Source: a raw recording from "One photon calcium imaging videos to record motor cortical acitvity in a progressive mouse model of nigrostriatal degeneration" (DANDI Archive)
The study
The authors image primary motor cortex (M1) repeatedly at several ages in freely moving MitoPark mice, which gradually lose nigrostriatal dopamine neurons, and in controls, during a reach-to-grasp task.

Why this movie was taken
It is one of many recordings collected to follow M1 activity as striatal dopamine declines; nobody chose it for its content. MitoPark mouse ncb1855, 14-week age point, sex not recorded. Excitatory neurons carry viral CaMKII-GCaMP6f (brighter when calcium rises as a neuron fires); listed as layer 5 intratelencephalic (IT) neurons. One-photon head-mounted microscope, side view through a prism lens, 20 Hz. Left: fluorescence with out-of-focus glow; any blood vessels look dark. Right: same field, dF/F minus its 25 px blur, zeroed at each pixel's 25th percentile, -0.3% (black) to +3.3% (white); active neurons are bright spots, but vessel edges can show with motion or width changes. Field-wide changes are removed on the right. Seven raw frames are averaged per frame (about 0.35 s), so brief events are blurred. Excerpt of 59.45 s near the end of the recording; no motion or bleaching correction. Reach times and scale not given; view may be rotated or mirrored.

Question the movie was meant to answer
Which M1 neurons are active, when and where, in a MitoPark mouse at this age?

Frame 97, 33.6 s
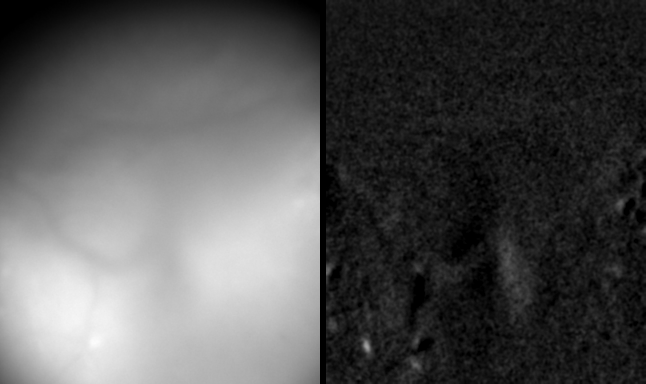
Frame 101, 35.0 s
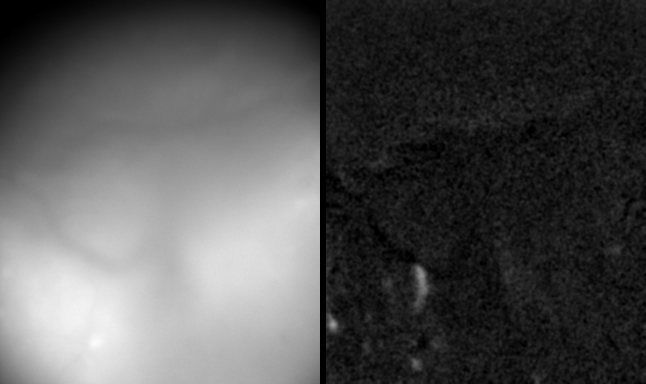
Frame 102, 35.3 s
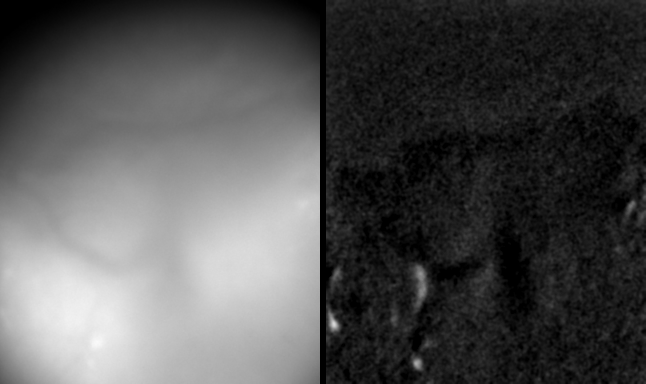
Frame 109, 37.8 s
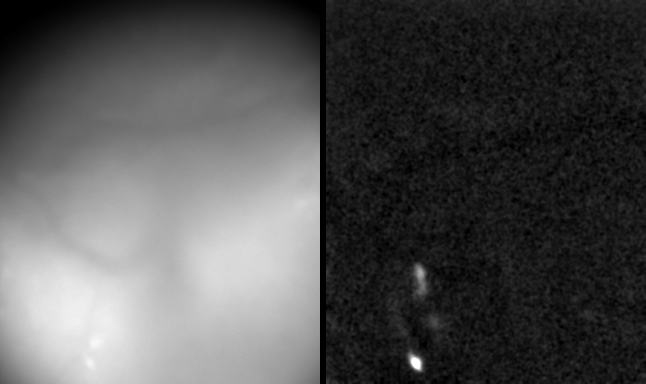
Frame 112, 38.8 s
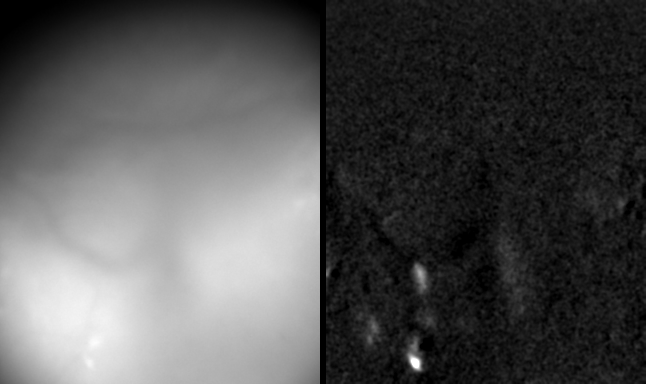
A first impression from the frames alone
The bright vascular state starts at the branch point and retreats back to it, which fits poorly with a passing plasma plug. Seen: a compact bright source sits at the take-off at 28.3-30.8 s with the branch dark just below it. The same bright-above-dark layout returns at 33.9 s, then brightness reaches down the branch. From about 35 to 39 s the crescent shortens from its lower end while the branch-point end stays bright, then breaks into two spots (39.9 s) and one (40.6 s). Inference: a red-cell gap moving down the branch should clear first at the take-off, but here the last part to brighten recovers first. That suggests narrowing centred on the branch point, refilling from the far end, or a stalled column with red cells packed below plasma. Contractile sphincters at branch points are known in mouse cortex, although an onset within about 0.35 s is fast for contraction.

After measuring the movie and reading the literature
A cortical side vessel blanks for six seconds
Once, in one of six movies, the first stretch of a small brain vessel lost its dark, blood-filled look for about six seconds, starting where it leaves a larger vessel; this fits a brief local stall or pinch of blood flow better than a passing pocket of plasma, but the cause was not tested.

Measurements that would settle the cause, such as lumen width, red-cell flux and 20 Hz frames, are not available here. What follows rests on one event in one branch, in 1 of 6 movies.

A thin dark branch leaves the lower loop of a larger vessel in this side view of motor cortex. Between about 34 and 40 s its first stretch ceases to be dark. This is visible in the plain fluorescence and is about six standard deviations from the rest of the clip. Near the take-off the change has the width and position of the vessel itself, so the simplest reading is that less blood absorbs light there.

The reader's main point holds. The change begins at the take-off and reaches about 30 px down in one or two averaged frames. A forerunner at 28.7-29.4 s touched the take-off only. The zone then stands still: contrast is wholly lost at the take-off and about normal some 35 px below, while the parent vessel does not change. A gap carried through by flow should travel on, and this one does not.

Two parts are overstated. The retreat is small: the faint lower reach fades within about two seconds, then the edge holds until a quick collapse after frame 114. And recovery does not end at the branch point: the last residue lies about 15 px below it, though this rests on three frames.

Shift and focus are poor explanations: displaced or blurred copies do not erase the branch. Yet shift does correlate mildly with contrast outside the event (r = 0.43), and focus index rises slightly during it. A calcium flash is unlikely given the vessel-shaped profile and flat plateau, but contrast slightly overshoots the vessel-free level at the take-off, which emptying alone does not predict.

What remains is a short stall with a plasma-filled inlet, or a pinch or collapse of the same stretch. I favour the stall slightly, because the branch is darker before and after and because closure would have to be very fast: induced constriction takes 0.6 s to reach a quarter of its peak. Onset fell in the largest brain shift of the clip, but other shifts did nothing.

None of the five other movies gave a convincing match, with a detector that can miss partial events. I found no vascular passage in the source paper. Brief spontaneous stalls, and red-cell stalling at contractile branch-point sphincters, are already published. What is left as new is the pattern of a single event, seen without vessel dye in a freely moving animal.

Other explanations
1. Local narrowing or passive collapse of the first segment (about 35%). For: anchored, tapering, stationary, trunk unchanged. Against: speed. Optogenetic arteriole constriction starts at 266 ms and takes 0.6 s to 25% of peak, whereas here contrast is lost in 0.35-0.7 s. Passive squeeze is possible: onset falls in the largest tissue shift of the clip (frames 96-100) and the precursor with a smaller one (frame 83), but jumps at frames 3, 62, 68 and 78 gave nothing. No statistical test is possible with two coincidences.
2. Red-cell gap carried along as a unit (about 5%). The onset fits; the standing lower edge and normal contrast at y>=304 do not. A gap that stops is the stall reading.
3. Tissue shift or focus change (about 7%). For: outside the event, shift correlates with top-band contrast (r = 0.43) and the focus index is slightly raised during it (up to 5.55 against 5.42 +/- 0.05). Against: shifts of +/-1.5 px or blur to 4 px leave the top site at -1.0% or darker, against +0.14% in the event; the plateau outlasts a change of shift sign; the trunk is stable. A true out-of-plane tilt was not simulated.
4. Calcium flash in a process over the vessel (about 8%). For: the excess at the take-off. Against: vessel-shaped profile, darkening before and after, no decay. A dendrite-like event in another movie peaked and decayed in under 4 s.

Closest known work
Nearest: PMC6971292 (opened): contractile sphincters at mouse cortical branch points; constriction in spreading depolarization occasionally stalls red cells there and occludes the first-order capillary; also plasma skimming. Same: site and local loss of red-cell flow. Differs: two-photon, evoked, vessel type known.
PMC10495839 (opened): spontaneous capillary stalls, most under 8 s. Same: duration. Differs: no emptying pattern along one vessel in the passages read.
PMC12340613 (opened): brief stalls, also in healthy awake mice, with rapid oxygen loss. Differs: oxygen readout.
PMC11537984 (opened): stalling near contractile pericytes in Alzheimer's mice. Differs: disease, labels.
PMC9481242 (opened): used for constriction speed only.
PMC9036719 (opened): miniscope vessel imaging with dye after injury.
PMC12634987 (opened): sphincter myogenic tone; no matching event in passages read.
Left as new: only the space-time pattern of one event, seen by absorption shadow without vessel dye in a freely moving mouse.

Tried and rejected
Could processing have made it? The blur-subtracted panel: no, the branch vanishes in the left panel too, although the dark areas on the right depend partly on its percentile zero. Averaging seven frames: cannot create a 16-frame loss, but hides speed and may smooth the onset and gradient. Excerpting: the clip holds 59 s, so how often this happens is unknown. Shift and blur simulations: rejected as cause. Repeated frames or saturation: none. Trunk narrowing: none. Width change: not resolvable. Branch missing at 18 weeks: focus differs, no claim of vessel loss. Movement as trigger: not testable. No scale, so no micrometres. Other detector hits in the main movie sat beside a bright cell body (y 331-341) or were small.

